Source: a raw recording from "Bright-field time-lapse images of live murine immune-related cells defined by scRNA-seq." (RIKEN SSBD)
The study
The depositors filmed single live mouse cells in bright field (Nikon Ti2-E, inverted, 20x objective), then isolated each with an automated cell picker and profiled it by single-cell RNA sequencing, which gave its type. One set covers three cell lines; the other, including this movie, covers primary peripheral blood mononuclear cells (CD4+ T, CD8+ T and B cells).

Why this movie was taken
It is one of many recordings linking a cell's label-free appearance to its sequenced type; it was not chosen for any event and may be uneventful. The cell was typed as CD4+ T. No treatment, stimulus or control is recorded; genotype, medium, temperature and substrate are unknown. There is one greyscale panel and no fluorescent marker: brightness is optical contrast and depends on focus. 30 frames, 1 min apart, 0 to 29 min, one focal plane. The field is 32 x 32 µm, enlarged 4x (bicubic) to 0.08 µm per pixel from 0.32, so fine detail is limited. Contrast is fixed; no frames were dropped or averaged. The crop appears re-centred on the cell (inferred), so travel across the dish cannot be read.

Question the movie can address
What do the cell's outline, size and internal contrast look like over 29 min, and do they change?

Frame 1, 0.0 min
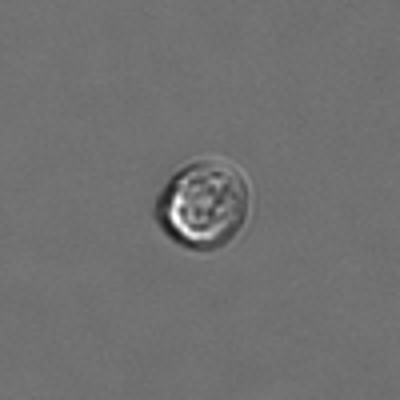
This CD4+ T cell is rounded and compact, and it looks like a small lymphocyte that is neither spread nor strongly polarised. It measures roughly 7 to 7.5 µm across, in the usual range for a resting mouse T cell; activated blasts are typically larger. Size alone cannot establish its activation state, and its sequenced identity could not be read from this image.

In such cells a large nucleus of condensed chromatin fills most of the volume, leaving a thin shell of cytoplasm with mitochondria and a few vesicles. A contractile actin cortex under the membrane holds the cell round. When chemokines, adhesion or antigen-receptor signals remodel that cortex, T cells elsewhere are known to polarise, with a leading edge and a trailing uropod, within minutes.

Here the outline is smooth except for a blunt corner on one flank, which could be a small cortical bulge or a short protrusion. The mottled interior probably combines nuclear texture with overlying organelles, but unlabelled contrast cannot separate them, and the uneven rim may partly reflect focus or illumination. The membrane appears continuous, with no obvious blebbing or collapse, as expected of an intact cell. With no stimulus recorded, the movie tests whether this shape, size and texture hold over 29 min.

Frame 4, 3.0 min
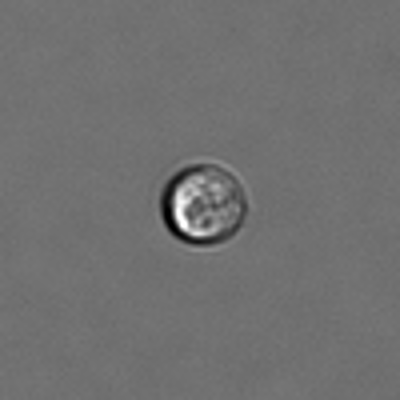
The T cell rounds up as its corner disappears within the first minute, so that corner was short-lived and not the start of a lasting uropod or leading edge. The outline becomes slightly angular again at 2 min, then nearly circular at 3 min, with at most a faint point on the opposite flank. Probably the actomyosin cortex pulled a small bulge back in, and cortical tension restored the sphere. A loosely attached cell could also have rolled and turned the bulge out of view.

The cell's apparent width falls from about 7.5 to 7 µm, partly because the corner is gone; a slight focus change could account for the rest, so this does not show volume loss. Its internal pattern differs at every minute and is coarser by 3 min. Organelle movement, rotation of the cell or nucleus, and focus drift could each contribute. The membrane still looks continuous, without obvious blebbing.

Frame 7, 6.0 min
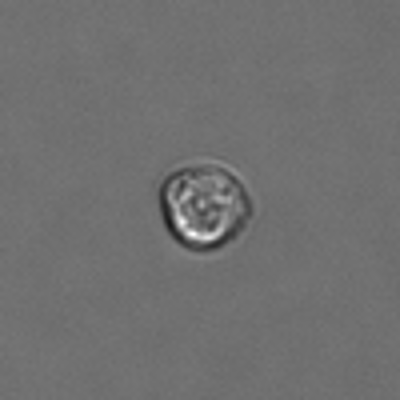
The T cell leaves its rounded state and deforms anew each minute, so the sphere at 3 min was a passing shape. It becomes slightly oval at 4 min and gains a shallow dent along one side by 5 min. At 6 min that dent is no longer evident, and the cell has a blunt, uneven bulge on the flank where a faint point showed at 3 min, plus a weaker shoulder opposite. Probably the actin cortex is locally weakening, pushing out and contracting again, as in the low-level ruffling of other lymphocytes. Rolling may contribute, but turning one fixed shape explains this succession less easily.

No bulge has yet lasted long enough to define a front or uropod. The width returns to about 7.4 µm, bulge included, which argues against the earlier narrowing being lasting volume loss. The interior keeps rearranging, though the thinner, more even rim suggests that focus or tilt changed too.

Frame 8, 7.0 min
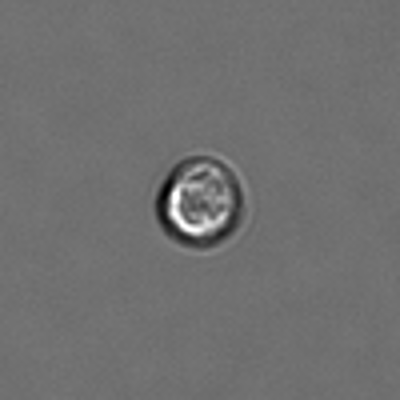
The T cell withdraws the uneven bulge within a minute and becomes a smooth oval, so that bulge, like the earlier corner, founded no front or uropod. The cell is now about 6.9 by 7.6 µm, with its long axis roughly perpendicular to the one the bulge gave it. Its projected area is nearly unchanged, which fits a cell of constant volume being reshaped. Probably cortical actomyosin pulled the bulge in and the displaced cytoplasm settled elsewhere. A roll could also have hidden the bulge and shown another profile.

A blunt angle remains on the flank opposite the lost bulge, too slight to call a new protrusion. The interior has rearranged again, with a short, dark, elongated feature near one end of the oval that could be an organelle, a nuclear indentation or a membrane fold. The thicker, stronger rim suggests the cell's height or focus shifted, so internal movement cannot be isolated.

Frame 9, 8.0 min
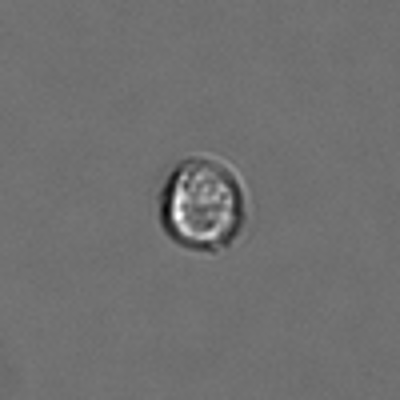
The T cell keeps its oval axis for a second minute and reworks its surface locally, most clearly at one end. There the smooth rim of 7 min is now interrupted by a small notch between two short points, and finer nubs have appeared on both flanks. Probably actin is pushing out small folds or ruffles, with the notch as the gap between them. A tiny bleb or a thin protrusion crossing the rim could look similar. A membrane tear is unlikely, since the cell keeps its contrast and nearly its size.

The cell is slightly slimmer, about 6.5 by 7.7 µm, a difference close to measurement error. The blunt angle on its flank has flattened, so that too was transient. The dark elongated feature is no longer recognisable and the interior is finer-grained. The rim has also faded at the end opposite the notch, so tilt or focus may have revealed some of this detail. One frame cannot establish polarity.

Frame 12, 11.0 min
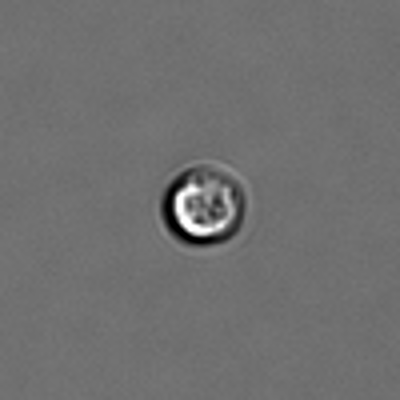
The T cell takes back its surface irregularities and rounds up, returning to the near-spherical form it had at 3 min. By 9 min the notch and points are gone, so they were short-lived folds or ruffles, or a passing tilt or focus effect, and not damage. A slight corner on one flank at 9 min is lost in turn. At 10 min the cell is a lopsided oval, flattened along one side, and by 11 min it is nearly circular, about 6.6 µm across.

Its projected area is perhaps a tenth smaller than at 8 min. Probably cortical tension drew a somewhat flattened cell into a taller sphere, which would also refract light more strongly, as the heavier rim and bright inner ring suggest. Focus drift or an end-on roll of an oval cell could look similar, so volume loss is not shown. The interior now has coarse dark patches, which could be chromatin or organelles. No front or uropod has persisted.

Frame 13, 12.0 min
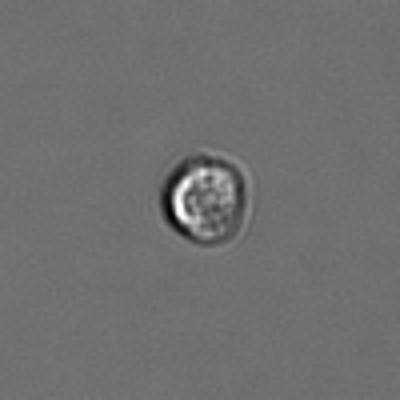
The T cell gives up its near-spherical form within a minute and becomes a blunt, lopsided oval, so rounding was again only a pause. It lengthens along one axis from about 6.6 to 7.3 µm while its width stays near 6.7 µm, bringing its projected area back close to the 8 min value. That recovery argues against lasting volume loss at 11 min. Probably cortical tension relaxed unevenly and the cell settled into a lower, broader shape, which fits the weaker rim and inner ring. An oval cell rolling back onto its side, or a focus shift, could give much the same change.

The outline is locally reworked too: two flanks are flattened, and a small nub roughens the rim at one end, perhaps an actin-based ruffle or fold. The coarse dark patches have given way to finer mottling, so they were not stable landmarks in this view. The cell still looks intact, and one frame of elongation does not establish polarity.

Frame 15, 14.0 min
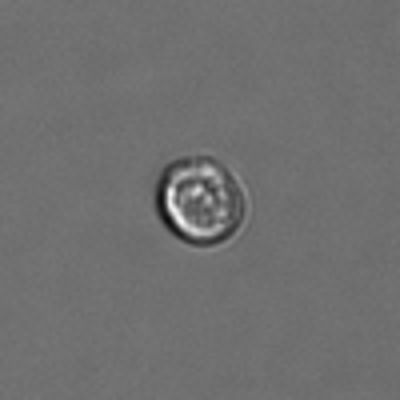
The T cell again makes a local bulge and takes it back, then settles into a smoother oval. At 13 min it tapers toward one end, while a blurred corner swells from the other, beside the earlier nub. By 14 min both the corner and the taper are gone, so neither founded a front or uropod. The cell is now about 7.6 by 6.8 µm, the size and elongation it had at 12 min within error, which again argues against progressive shrinkage.

Probably cortical actomyosin pulled the corner in. The cell may also have tilted or left focus briefly at 13 min, because its rim was then heavy even on the flank where it is usually pale, and it lightened again by 14 min.

Along that flank, a smooth crescent now separates the granular interior from the cell edge. It may be organelle-poor cytoplasm pushed out as a broad, shallow bulge, or the cell's sloping side made visible by uneven illumination or tilt. A faint pale line crosses the rim at the end where the corner was, perhaps a shallow membrane fold. The interior pattern has changed again, so no organelle can be followed.

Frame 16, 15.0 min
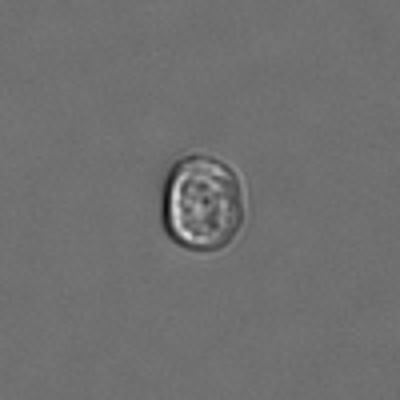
The T cell turns its long axis and lengthens a little, going from the oval of 14 min to one about 8.0 by 6.6 µm. Most of the visible change is in the direction of elongation and in straighter flanks, with only a modest gain in length. Its projected area stays within a few percent, so the cell is being reshaped or turned without evident volume change. Probably cortical tension shifted to new flanks and pushed cytoplasm toward the ends, though an oval cell simply rotating would account for the new axis.

The flank that carried the smooth crescent is now flattened, with a slight dent and a blunt shoulder beside it. Part of the crescent remains, although its shape has changed and mottling now reaches into it. That flank has had the paler rim in nearly every frame so far, probably from uneven illumination or tilt, so a lasting pale margin there is weak evidence for clear cytoplasm. At the end where the pale line was, that line is gone and layered bands lie between the granular interior and the edge, perhaps a membrane fold or thin cytoplasm. A small dark spot has appeared near the centre, possibly an organelle or condensed chromatin, although focus could also bring it out. No front or uropod is established.

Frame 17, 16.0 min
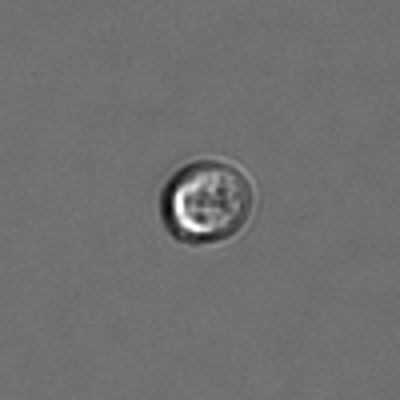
The T cell abandons its straight-sided elongated shape within a minute and lengthens almost at right angles to it, becoming a blunter oval with one rough corner and no trace of the dent or shoulder of 15 min. It is now about 7.6 by 6.7 µm, with its long axis close to the old short axis and its projected area about a twentieth smaller. Probably tension along the flanks relaxed, cytoplasm flowed back into them and the former ends drew in, though a roll could also swap the profile this way.

At the corner, on the side away from the lost dent, small nubs and fine grains roughen the rim, perhaps a new actin-based ruffle or a folded patch of membrane. Earlier corners vanished within a minute or so, so this one does not yet mark a uropod.

The rim and inner ring are stronger than at 15 min, as they were when the area was smaller still at 11 min. A taller cell would do this, but a focus shift can change rim and apparent area together, so neither reading is secure. The crescent, layered bands and central spot are no longer recognisable, replaced by coarser dark patches.

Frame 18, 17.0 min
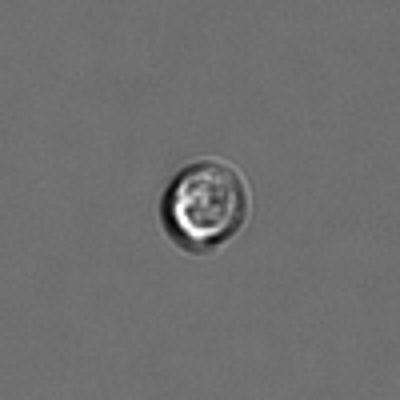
The T cell pushes out a smooth, shallow bulge at or beside the rough corner of 16 min, so this site stays active for a second frame instead of flattening as earlier corners did. The nubs and grains are gone, and the edge now extends beyond the dark rim as a paler lobe with a slight step on one side. Probably the cortex weakened there and pressure drove cytoplasm outward as a small bleb, or actin spread the ruffle into a broader fold. The granular interior does not visibly enter the lobe, which fits organelle-poor cytoplasm in either case.

The cell is now about 6.9 by 7.6 µm, longest toward the bulge, with its area essentially unchanged, so this is reshaping without evident swelling. The rim is about as strong as at 16 min, which makes a focus shift alone less likely, though a roll could still expose a lobe. The internal pattern has changed again. Two frames at one site remain too few to call a front or uropod.

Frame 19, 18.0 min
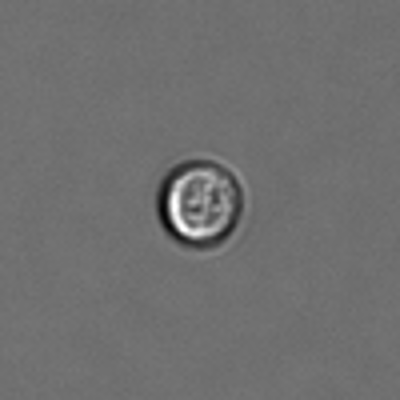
The T cell takes back most of the lobe within a minute, drawing the edge in to a nearly round outline with only a faint, blunt fullness left at that site. The activity there lasted about two frames, and then the lobe collapsed without becoming a front or uropod. Probably actin reassembled under the bulging membrane and myosin pulled it in, as in bleb retraction in other cells. A subsiding ruffle, or a roll that hid the lobe, remains possible.

The cell is now about 7.4 by 7.0 µm. It has shortened along the axis of the lobe and widened across it, and its projected area has not fallen. That fits cytoplasm returning from the lobe to the body, with no sign of volume loss. The rim is smoother and more even, so some tilt or focus change probably accompanied the retraction.

A pale band now separates darker patches in the interior, possibly a nuclear fold or overlying organelles. On one flank, fine grains interrupt the inner ring without deforming the outline, so they do not show a new protrusion.

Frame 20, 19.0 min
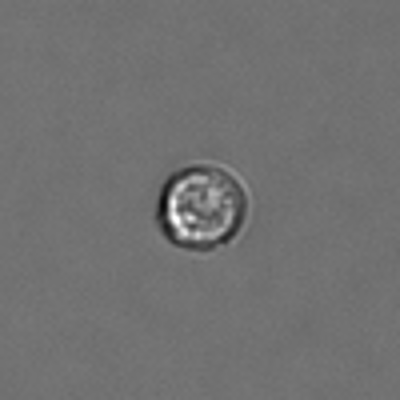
The T cell keeps its nearly round body but roughens its surface again, so the smooth edge at 18 min was another brief pause. A small nub now projects from one flank, and a separate step or shallow notch breaks the rim about a quarter of the way around. Probably actin is raising small ruffles or membrane folds at several places while cortical tension holds the overall shape. Small blebs could look similar, and the thinner, less even rim means tilt or focus may have revealed some of this relief.

The cell measures about 7.1 by 6.8 µm, with its area essentially unchanged and its slight long axis turned, so no swelling or shrinkage accompanies the roughening. The pale band inside is gone, replaced by finer mottling and a bright spot near the inner ring, possibly a vesicle or a focusing effect. The inner ring remains interrupted on the flank that was grainy at 18 min, but without a bulge there. Scattered irregularities do not define a front or uropod.

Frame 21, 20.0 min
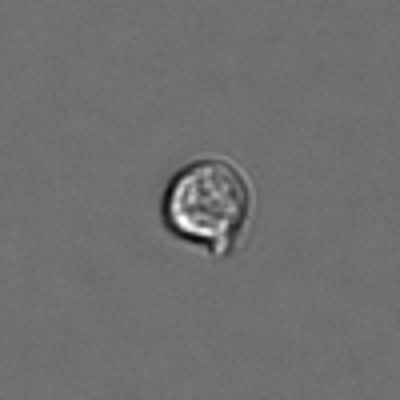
The T cell pushes out its most distinct protrusion so far, a blunt stub about 1 µm long and 1.5 µm wide, at or beside the step in the rim at 19 min. That step may therefore have been the start of this outgrowth. The stub's pale core joins the cell's inner ring, and one flank runs straight into it while the other meets it at a sharp angle, so it looks drawn from the cell and not like attached debris.

Probably the cortex gave way locally and pressure drove in cytoplasm, or actin extended the membrane. A small tail held by adhesion, or a fold turned into view by rolling, is also possible. The other nub of 19 min, about a quarter of the way around, is gone and the rest of the rim is smooth, so the visible deformation is now concentrated at one site.

The body remains about 6.9 by 6.7 µm, without evident shrinkage. This is the clearest asymmetry yet, but one frame cannot make it a uropod or leading edge.

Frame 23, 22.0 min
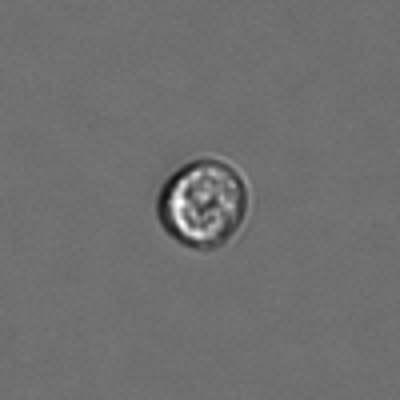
The T cell takes back the stub within a minute, so even its most distinct protrusion founded no uropod or leading edge. By 21 min the cell is a smooth, slightly lengthened oval, about 6.6 by 7.2 µm, with no tether or detached fragment visible. Withdrawing about 1 µm in under a minute fits bleb retraction as known in other cells: probably actin reassembled under the membrane and myosin pulled it in. A collapsing actin fold, a released adhesion or a roll that hid the stub remains possible, especially as the rim thickens too.

By 22 min the cell broadens to about 7.2 by 7.4 µm and turns angular, with a blunt corner on one flank, away from the stub site, and a flatter side near that site. Probably cortical tension relaxed unevenly, letting the cell settle lower; a focus shift may add to the apparent broadening, so swelling is not shown. Coarse dark, curved patches replace the finer interior, perhaps condensed chromatin or overlying organelles.

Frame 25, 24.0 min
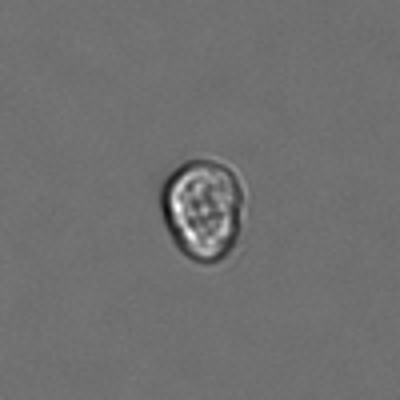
The T cell makes its largest shape change so far, turning from a round, cornered body into an egg about 8.5 by 6.7 µm, longer than at 15 min. At 23 min the blunt corner is sharper and sits beside a shallow dent, and the granular interior stays out of it, as expected of a small cortical bulge filled with clear cytoplasm. By 24 min the corner is gone and the cell tapers to a broad end roughly an eighth of the way around from that site, with granular material well inside the taper. The whole body has therefore probably been reshaped, perhaps including the nucleus.

Its projected area is about 6 to 9 percent larger than at 22 min, and the largest so far. A lower, more spread-out profile, or an elongated cell lying flatter, would explain that without swelling, which one plane cannot test. Probably cortical actomyosin squeezed the flanks and drove cytoplasm toward the weaker end; a step on one flank and a faint dent on the other fit uneven contraction. Rolling could hide the corner, but the new length makes reshaping likelier. This resembles early polarisation in other lymphocytes, but one frame cannot establish a front or uropod.

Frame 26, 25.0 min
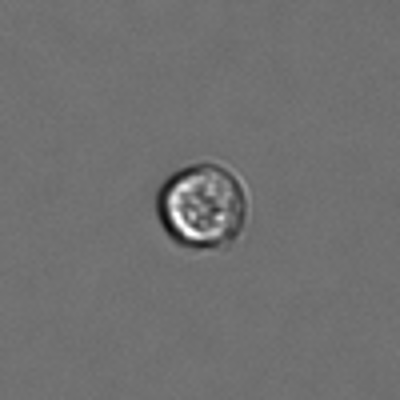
The T cell pulls in its taper within a minute and returns to a nearly round body, so the elongation at 24 min was a brief deformation and not lasting polarisation. Length drops from about 8.5 to 7.3 µm while width grows slightly, from about 6.7 to 6.8 or 7 µm, as if some cytoplasm flowed back from the tapered end into the flanks. Probably flank contraction relaxed and cortical tension restored the rounder form. An end-on roll could also shorten the profile. The area is perhaps a tenth smaller than in the egg, back in the usual range, and a taller cell could explain that without volume loss.

The flank that carried the step now has a smooth, thin-rimmed crescent outside the granular interior, ending in a dark notch where the rim is interrupted. This may be a broad, shallow bleb or membrane fold filled with organelle-poor cytoplasm, with the notch as its edge. This flank has been the pale-rimmed one, and the opposite side the dark-rimmed one, through almost the whole movie, probably from uneven illumination or tilt, so the thin rim by itself says little; the notch is the newer feature. The rest of the outline stays continuous, with no sign of collapse.

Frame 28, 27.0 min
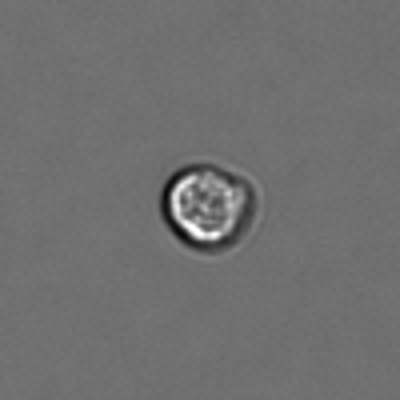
The T cell keeps one flank active for a third frame, first holding the crescent from 25 min and then turning it into an uneven bulge. At 26 min the notch has closed and the crescent is broader, with a pale band on its inner side and some mottling within it. By 27 min the same flank projects as a blurred lobe, with a blunt shoulder and shallow dent near the end opposite the lost notch. That change of outline is firmer evidence for a real bulge than the pale crescent, because this flank has had the thinner rim through most of the movie.

Probably the cortex there stays weak or is being remodelled, so pressure or actin growth pushes out a broad bleb or fold. Rolling could instead bring one existing bulge to the side.

The cell measures about 7.7 by 7.0 µm, so the smaller area at 25 min was not lasting volume loss. The heavier, diffuse rim suggests a height or focus change that may exaggerate this recovery. Three frames at one site hint at asymmetry but do not establish a front or uropod.

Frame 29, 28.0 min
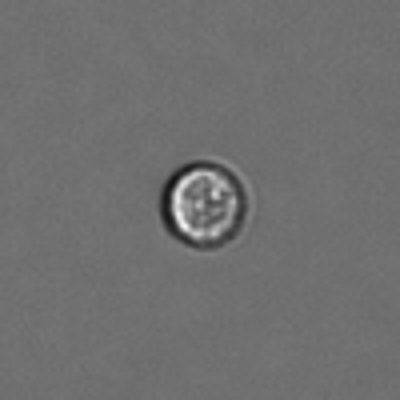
The T cell draws the bulging flank back in within a minute and returns to a nearly round outline. Even its longest-lasting active site, visible from 25 to 27 min, therefore produced no lasting front or uropod. The lobe, blunt shoulder and dent are gone, and the rim now runs smoothly across that flank. Probably actin rebuilt the cortex there and myosin pulled the membrane in, as in bleb retraction in other cells. A subsiding fold, or a roll that hid the lobe, could look similar.

The cell narrows from about 7.6 to 7.0 µm across the former bulge, while its other axis stays near 7.2 µm. The area falls by perhaps a twelfth, mostly where the lobe was, so volume loss is not shown. A slight flattening persists on the flank roughly opposite. Inside, a bright spot appears just within the retracted flank, possibly a vesicle or a focusing effect, and the mottling has changed again.

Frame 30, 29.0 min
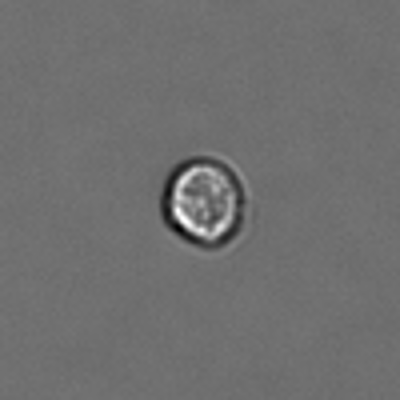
The T cell lengthens modestly once more, from nearly round to a lopsided oval about 6.7 by 7.5 µm with unchanged projected area. The flattening opposite the retracted flank is now a straighter facet, ending in a blunt corner that narrows one end. Probably cortical tension tightened along the facet and cytoplasm shifted lengthwise. Two bright internal spots, near the centre and inside the retracted flank, keep roughly their positions, although the second fades. If they are the same structures, a large roll is unlikely, which favours real reshaping. A small pale break in the rim on the retracted flank may be a membrane fold or tiny bleb.

Over 29 min, the cell stays compact at about 7 µm, with a continuous outline and no evident lasting volume change. Its surface bulges and retracts repeatedly, usually within one to three minutes, without establishing a front or uropod. This fits a living lymphocyte with an active cortex but no sustained polarity, though neither its activation state nor the motor behind these changes can be read here.

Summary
This CD4+ T cell behaves like a small, loosely attached lymphocyte whose surface is repeatedly deformed and rounded up again. Probably an actomyosin cortex holds the cell round, while local weakening or actin growth lets small bulges form before contraction withdraws them; no molecule was labelled.

The corner at 0 min was gone within a minute, and the cell was nearly spherical at 3 and 11 min. Between these pauses it became oval, dented or angular, and between 15 and 16 min its long axis swung almost at right angles. A lobe poor in granular material formed at 17 min and was mostly withdrawn by 18 min. A stub about 1 µm long appeared at 20 min and was gone at 21 min. The largest deformation came at 24 min, when the cell reached about 8.5 by 6.7 µm, then rounded at 25 min. One flank stayed active from 25 to 27 min and smoothed at 28 min. The cell ended as a lopsided oval, without a lasting front or uropod.

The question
The movie answers this partly. The outline clearly changes: compare the corner at 0 min, near-circle at 11 min, lobe at 17 min, egg at 24 min and faceted oval at 29 min. A B cell filmed the same way stayed much rounder (length about 1.06 times width on average, against 1.11 here and 1.27 at 24 min), so the method alone does not make such shapes. Another CD4+ T cell from the same plate was about as restless as this one. Size shows no significant trend. The cell stays near 7 µm across, and its projected area is about 39 µm², ranging from about 12% below to 9% above, although one plane cannot measure volume. Internal contrast also changes, from fine mottling to coarse patches and back, with rim strength varying (heavy at 11 min, light at 0 and 15 min). The area tends to be smaller when the rim is heavier, as expected if the cell rounds up taller, but focus can alter both. The rim is darker on the same side in almost every frame, and on other sides in other recordings, so that asymmetry is probably optical. Organelle movement, rolling and focus cannot be separated, so the movie does not show what the interior did.

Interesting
1. The lobe at 17 min excludes most granular material, and protrusions usually vanish within one to three minutes. Blebs in other cells expand in tens of seconds and retract over one to two minutes (PMC4632591), so this could mean pressure-driven blebbing more than actin-driven ruffling. I am moderately sure the bulges are real, but unsure of the mechanism. In chemokine-treated human T lymphoblasts, blocking myosin II or Rho-kinase left round cells with small ruffles, while disrupting actin left smooth spheres (PMC3131241). Seconds-scale imaging of membrane and F-actin with each inhibitor could therefore separate the two.

2. The elongation at 24 min carried granular material into the taper, then reversed within a minute. It could be an aborted attempt at polarisation, or just uneven contraction. Confidence is low, from one event. Human T lymphoblasts in suspension were mostly spherical with 18% polarised before chemokine and 61% fully polarised 15 minutes after (PMC3131241), so labelling myosin and the centrosome, then adding chemokine, could show whether such shapes become stable.

3. The internal pattern seldom persists between frames: neighbouring frames resemble each other little more than distant ones, with the clear exception of 28 and 29 min, where two bright spots stay in place. One frame a minute is therefore too slow to follow the interior. Whole-cell rolling, nuclear rotation, focus drift or organelle traffic could explain this. Confidence in any one is low. Rapid z-stacks with nuclear, mitochondrial and surface markers would separate them.

